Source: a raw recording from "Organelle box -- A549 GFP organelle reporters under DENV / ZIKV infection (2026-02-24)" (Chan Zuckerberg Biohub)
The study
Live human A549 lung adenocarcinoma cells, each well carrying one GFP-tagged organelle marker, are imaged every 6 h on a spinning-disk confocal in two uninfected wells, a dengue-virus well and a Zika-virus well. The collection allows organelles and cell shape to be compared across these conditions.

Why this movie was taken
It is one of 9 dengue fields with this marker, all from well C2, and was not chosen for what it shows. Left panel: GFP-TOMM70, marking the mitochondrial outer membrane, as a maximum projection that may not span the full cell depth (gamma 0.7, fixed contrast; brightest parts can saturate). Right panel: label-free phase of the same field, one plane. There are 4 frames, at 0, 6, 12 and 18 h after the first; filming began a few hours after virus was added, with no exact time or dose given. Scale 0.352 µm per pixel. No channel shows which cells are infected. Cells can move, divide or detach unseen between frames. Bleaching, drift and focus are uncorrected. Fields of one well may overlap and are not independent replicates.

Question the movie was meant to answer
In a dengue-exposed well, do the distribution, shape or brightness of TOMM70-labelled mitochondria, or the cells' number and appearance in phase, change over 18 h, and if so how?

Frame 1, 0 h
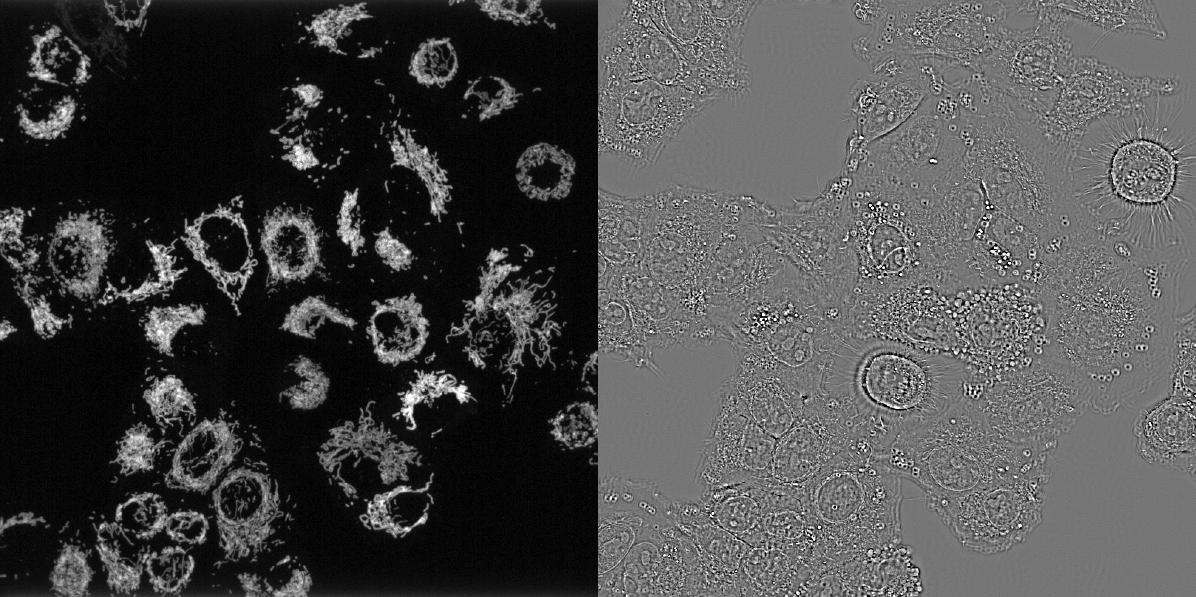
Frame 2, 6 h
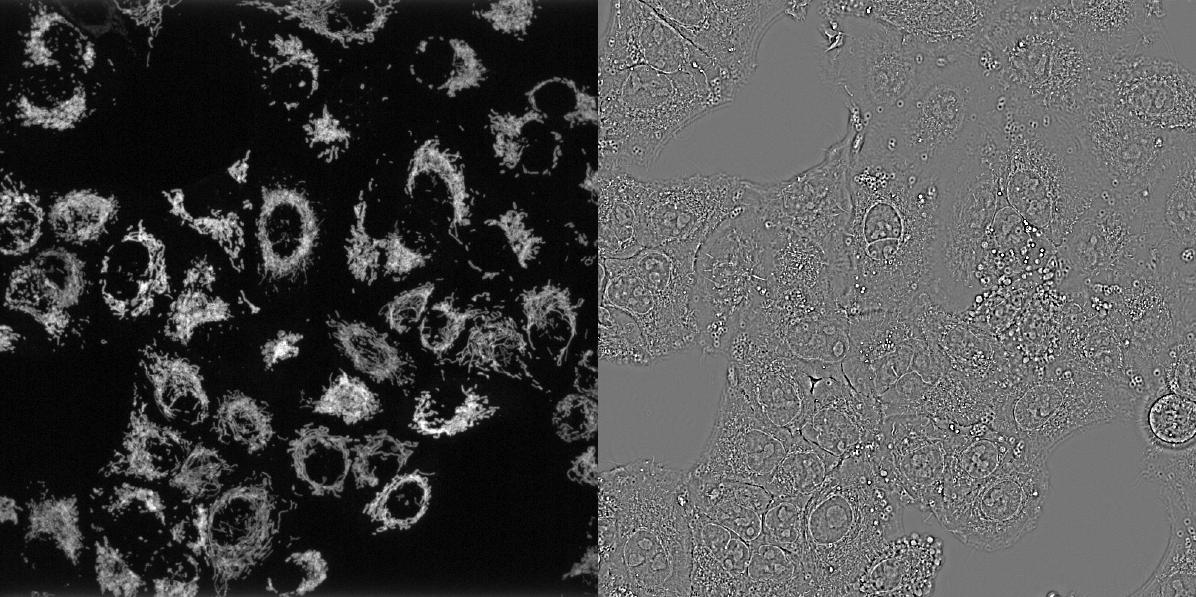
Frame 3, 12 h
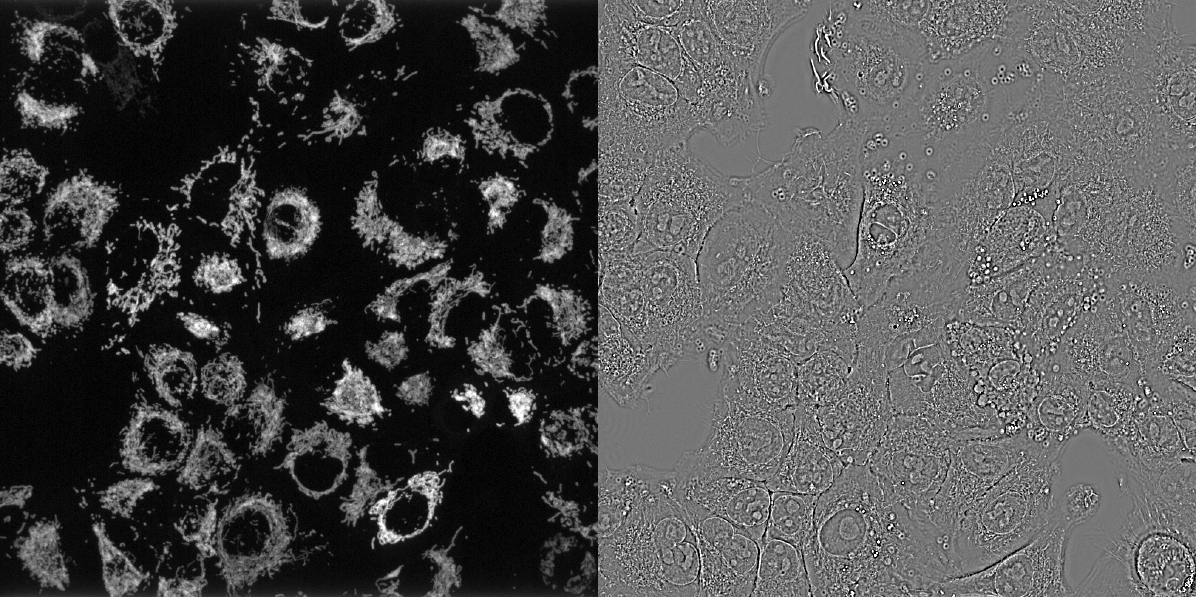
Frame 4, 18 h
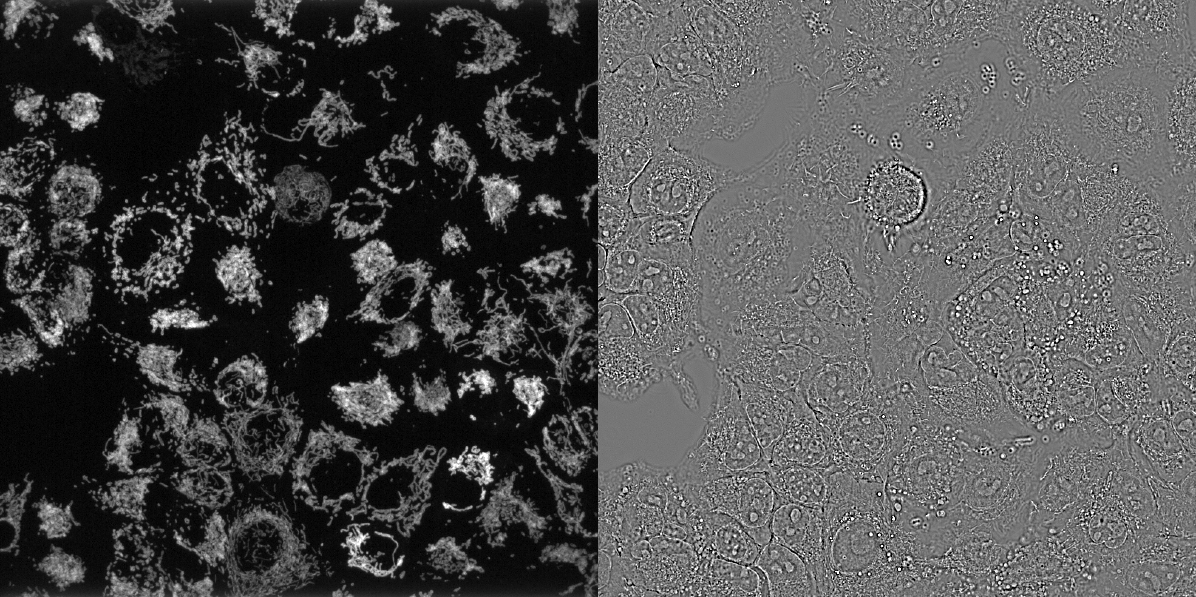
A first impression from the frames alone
Two adjacent cells convert from connected networks to many short mitochondria while their neighbours keep tubules. Frames: networks here are ring- or crescent-like and tubular at 6 h, looser and branched at 12 h, and split into many short pieces spread widely around large dark nuclear regions at 18 h. Neighbours stay compact or tubular. Earlier notes measured a marked fall in longest connected length. Established: impaired fusion or raised fission does this, and dengue protease cleaves mitofusins in A549 cells (cited in the notes). Inference: two neighbours changing together could be a local infection focus, sisters sharing a state, or a stress, senescent or polyploid phenotype. Very flat spreading also makes separate pieces easier to resolve.

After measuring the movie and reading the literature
Mitochondria in two spreading cells become more broken up
Over 18 hours in a dengue-exposed well, mitochondria in two neighbouring lung cancer cells spread out and went from one main connected network to many shorter pieces, clearly in one cell and less securely in the other, with nothing to show that infection caused it.

Missing first: nothing shows which cells are infected, no z-stack was available, and cells were matched across 6 h gaps by position and phase.

Mitochondria fuse and divide, and the balance sets whether a cell holds a network or separate rods. Two adjacent A549 cells in this dengue-exposed field shift towards rods while spreading. By the main measurement the largest piece falls from 90-95% to 24-40% of mitochondrial length, and pieces rise from 6-9 to 41-44. Free ends per length rise 1.3-1.9 times in the left cell and 2.4-3.9 times in the upper cell, depending on threshold. A first, cruder segmentation saw the change only in the upper cell. So 2 of 2 cells fragment by the main method, 1 of 2 by every method.

Could processing have made it? The maximum projection can merge overlapping rods in a thick cell and separate them in a flat one; this is a real worry for the crowded left cell at 0 h. For the upper cell, whose tubules are thin and single at 0 h, it is unlikely. Enlarging the early image leaves a network; shrinking or blurring the late one leaves pieces. No frames were averaged over time, and saturation is negligible.

Is it special? None of 3 measured neighbours converts, though two drift mildly the same way. In three uninfected fields, 0 of 7 followed cells make the whole change, but identities at 18 h are uncertain for four and one was lost after 12 h. Two of the 7 are fragmented already at 0 h, and one of these fragments further. The state is therefore not peculiar to virus; the full conversion may be rare, and seven cells cannot settle that.

Is it dengue? Apart from the pair, this field rises from an unusually low 25.5 to 31.5 ends per 100 µm, ending at the uninfected level of 31.4-32.7; the second dengue field stays near 30. The only other strong shift is one Zika field, where highly fragmented windows rise from 4% to 26%, a separate lead from one field.

Dengue protease cleaves mitofusins in A549 cells, and protease-expressing cells have short mitochondria (PMC4696832). That makes infection plausible (about 30%), not shown. I slightly favour an ordinary cell-state change shared by neighbours (about 45%), then stress or senescence. These weights are judgement.

No paper accompanies the record. What is left as new is one live pair. Decisive tests: viral antigen staining of the same cells after filming, z-stacks, and blind counts of conversions across all fields.

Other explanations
1. Dengue effect, for example mitofusin cleavage: about 30%. For: reported in A549; no full conversion in 0 of 7 uninfected cells; the rest of this field also rises. Against: no infection label; second dengue field flat (29.5 to 29.9); rest of this field only reaches uninfected levels; published doses and times mostly higher and later.
2. Stress, senescence, polyploidy or early death: about 15%. For: large flat cells with large nuclear holes. Against: no rounding or signal loss in A or B by 18 h. DNA content and stress markers untested.
3. Projection, crowding or segmentation: about 7% for the pair, higher for A alone. For: the projection merges overlapping rods when cells are thick, A is crowded at 0 h, and one segmentation sees no change in A. Against: B's thin single tubules at 0 h and the tests of a check.
4. Mistaken identity between frames: about 3%. The 0 to 6 h link is loosest.

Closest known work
Nearest: PMC4696832 (passages read). Dengue reduces mitochondrial mixing in fused A549 cells at 24 h, viral protease cleaves MFN1 and MFN2, and cells expressing active protease have short mitochondria. Same: cell line, virus and fragmented outcome. Differs: infection is known there and moi is 5-10. Left as new: only 6-hourly following of two unlabelled spreading cells.
PMC7381349 (passages read): Zika, 48 h, about 54% of retinal pigment epithelial cells fragmented; fixed cells.
PMC7785723 (abstract only): Zika, fragmentation at 24 h and lower mitofusin 2 in neural stem and glioblastoma cells.
PMC3447926 (abstract only): A549 mitochondria described as elongated with Drp1 defects.
Dengue-induced elongation: recalled only, not found in searches 26, 34, 36, 38.

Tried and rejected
First segmentation cut continuous tubules and was replaced after viewing its label map; its null result for A is kept above as adverse evidence.
Dengue-wide effect: this field's counts rise (28.2 to 33.9), but from a low start and only to uninfected values without A and B; the second dengue field is flat.
Window percentiles: windows overlap, so no p value. Many top uninfected windows are sparse cell edges, not whole fragmented cells (a check picture), so they may understate how unusual A and B are.
Uninfected tracking: one further ring cell was discarded because its circle missed the same cell at 12 h. The high threshold makes several uninfected cells look fragmented too.

